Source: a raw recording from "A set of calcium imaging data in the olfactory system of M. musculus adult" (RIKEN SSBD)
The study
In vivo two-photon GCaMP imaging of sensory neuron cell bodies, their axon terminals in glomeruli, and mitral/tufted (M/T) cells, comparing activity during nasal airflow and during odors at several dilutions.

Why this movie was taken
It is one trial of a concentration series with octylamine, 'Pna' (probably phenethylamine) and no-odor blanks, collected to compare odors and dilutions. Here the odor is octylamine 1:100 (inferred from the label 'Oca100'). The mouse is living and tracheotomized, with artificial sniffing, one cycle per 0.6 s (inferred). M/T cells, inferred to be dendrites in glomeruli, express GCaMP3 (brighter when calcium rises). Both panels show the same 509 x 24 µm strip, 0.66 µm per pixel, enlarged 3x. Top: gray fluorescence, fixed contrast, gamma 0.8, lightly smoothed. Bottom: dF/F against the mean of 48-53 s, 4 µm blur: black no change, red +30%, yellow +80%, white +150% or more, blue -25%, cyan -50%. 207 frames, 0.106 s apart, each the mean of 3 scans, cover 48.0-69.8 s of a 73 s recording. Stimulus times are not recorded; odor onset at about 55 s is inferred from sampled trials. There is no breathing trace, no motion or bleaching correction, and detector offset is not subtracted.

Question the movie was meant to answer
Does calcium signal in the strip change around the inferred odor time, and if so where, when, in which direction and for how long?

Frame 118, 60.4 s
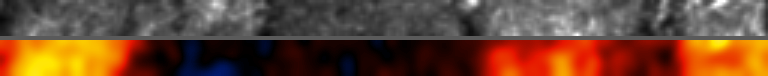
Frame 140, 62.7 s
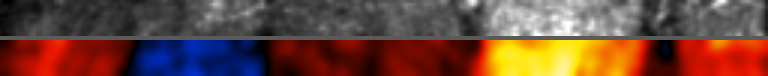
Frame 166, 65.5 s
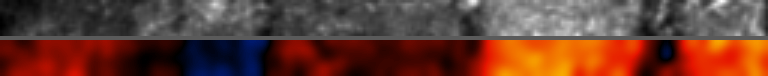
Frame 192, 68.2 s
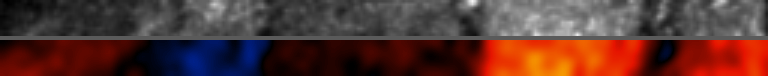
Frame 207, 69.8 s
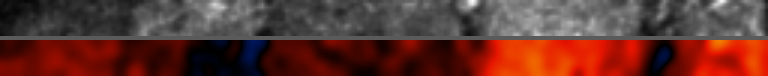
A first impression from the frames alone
The late-recruited glomerulus surges as the early responders collapse, then keeps a plateau for the rest of the movie. Calcium here ramps slowly, to about 35-40% above reference by 60.4 s. It then jumps to over 80% between about 61.7 and 62.7 s, while the dim neuropil and far end fall to 20-30%. It is still near 40% at 69.8 s. The same indicator drops with a time constant near 0.5 s elsewhere, so the plateau needs continuing calcium entry or very slow clearance. A step up exactly at the others' collapse suggests more than a slow odor response, perhaps release from lateral inhibition, an off-response, or an airflow transient added to a facilitated tuft. A no-odor trial also changes near 62 s, but only by 10-20%, and this site ends at or below reference there. The mechanism is inference.

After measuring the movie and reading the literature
One smell site keeps glowing after others fade
In one recording of a mouse given the amine octylamine, one patch of nerve-cell branches built up its calcium signal slowly, jumped within about one sniff near the time the odor seems to end, and then faded over many seconds while two neighbouring patches fell steeply within about a second.

What could not be tested comes first. Odor offset was not recorded, no trial is repeated, odor duration is not varied, and there is no sensory-terminal signal. The cause is therefore inference, from one mouse and one glomerulus.

With octylamine 1:100, the left (A) and far (E) territories respond at the first sniff near 55 s. A third territory (D) builds from about 58 s, steps up near 62 s and fades slowly. Per sniff it reads 12, 18, 21, 26, 31, 38%, then 60 and 72%, and is still 36-38% near 69 s. The step, +21.6 points, compares with -1 to +7 for the ramp. This step occurs in 1 of 5 trials. A raised late level occurs in 2 of 2 octylamine trials, 0 of 2 'Pna' trials and 0 of 1 blank.

Processing is an unlikely source. Movement is below a quarter pixel, no frames repeat, and the gray panel shows the same step in four windows. Averaging three scans into 0.1 s frames cannot create a change lasting seconds.

'Exactly as the early responders collapse' needs softening. D rises fastest at 61.97 s, A and E fall fastest at 62.29 and 62.39 s; with different sniff alignments D leads in 4 of 6 and ties in 2. Background territories change around then in all five trials, blank included, suggesting an airflow switch. The switch alone is not enough, since D does not step in the blank.

Slow clearance is unlikely: the same pixels fall from 40% to 5% in 0.9 s after 'Pna' 1:2700, though from a lower level. Sniff modulation in the plateau does not settle the matter; it is no larger than the pre-odor modulation of the other trials.

Simple release from lateral inhibition does worse. D climbs while A and E are high, and E's collapse after 'Pna' 1:100 brings no rebound. Relief as odor thins remains a real rival: D responds to weak 'Pna' but soon drops to baseline or below in strong 'Pna'. Also against a tidy octylamine story, D is suppressed during octylamine 1:2700, and another territory, B, rises late after both 'Pna' trials.

My best explanation, about even odds, is slow excitation during octylamine that lingers, plus a brief change at the air switch. PMC8059884 already reports slowly facilitating glutamate input, slow return after offset, and recruitment of slow responses at higher concentration. Only the single-sniff step is left as new, seen once. The source paper was not found in the open collection, so whether it plots this trace is unknown.

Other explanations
1. Release from lateral inhibition by A and/or E (about 0.15 as main cause). For: D steps as A and E turn down, and is suppressed in octylamine 1:2700 and 'Pna' 1:100. Against: D climbs 12 to 38% while A and E are high; its steepest rise precedes theirs by 0.3-0.4 s; in 'Pna' 1:100 E falls from about 110% to 0 with no rebound; in octylamine 1:2700 D rises while E returns to 90%. Release from A alone, on top of octylamine excitation, is not excluded.
2. Falling concentration relieving receptor block or network suppression (about 0.2). For: D reaches about +58% in 'Pna' 1:2700 but is at or below baseline about 2 s into 'Pna' 1:100; D, B and E all rise after offset in octylamine 1:2700. Against: D already ramps during octylamine 1:100, where concentration is unmeasured. Overlaps with the best explanation.
3. Airflow or valve response alone (about 0.05). D does not step in the blank (-2.2 points). A valve event acting on an already excited site is part of the best explanation.
4. Slow calcium clearance alone (about 0.07). Against: fast fall of the same pixels in 'Pna' 1:2700. The starting level was about half as high, so load-dependent slow clearance is not fully excluded.
5. Motion, focus, saturation, splice or display processing (<0.02).

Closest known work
NEAREST: PMC8059884 (opened at passages): glutamate onto M/T dendrites includes slow 'facilitating' rises and prolonged increases that return slowly after odor offset; higher concentration recruits slowly increasing responses in weakly responsive glomeruli. Same: slow rise, slow return, recruited at high concentration. Left as new: only a single-sniff step near the inferred offset, in one trial, with the neighbours falling just after.
PMC4219419 (opened at passages): with 15 s odors, mitral cells and glomerular interneurons often show slow rise and slow decay; about 25% peak within 3 s; occasional mitral-cell off responses. Differs: single cells.
PMC11908152 (opened at passages): increasing-decreasing and suppressed M/T glomeruli across concentration, like D with 'Pna'. No passage matched offset or rebound.
PMC3578271 (opened at passages): OFF responses in juxtaglomerular neurons, shown to follow offset by varying duration, the test missing here.
PMC6397952 (opened at passages): M/T spiking signals concentration decrements within a sniff.
PMC3610170 (opened at passages): sniff changes at offset can make apparent offset responses.

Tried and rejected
- Image shift, repeated frames, saturation: rejected. Display normalisation or ROI choice: step present in gray panel in four windows.
- Blank as explanation: no step.
- Smooth ramp: underpredicts D at 62.3 s, but the exponential nearly catches up by 63.2 s.
- 'D steps before A and E fall': held in 4 of 6 bin alignments, tied in 2; weakened to leads or coincides.
- 'Plateau sniff modulation proves renewed odor drive': dropped, since baselines of the other four trials are as large or larger.
- D as two independently timed glomeruli: column blocks step together and correlate at 0.93 or more; anatomy not settled.

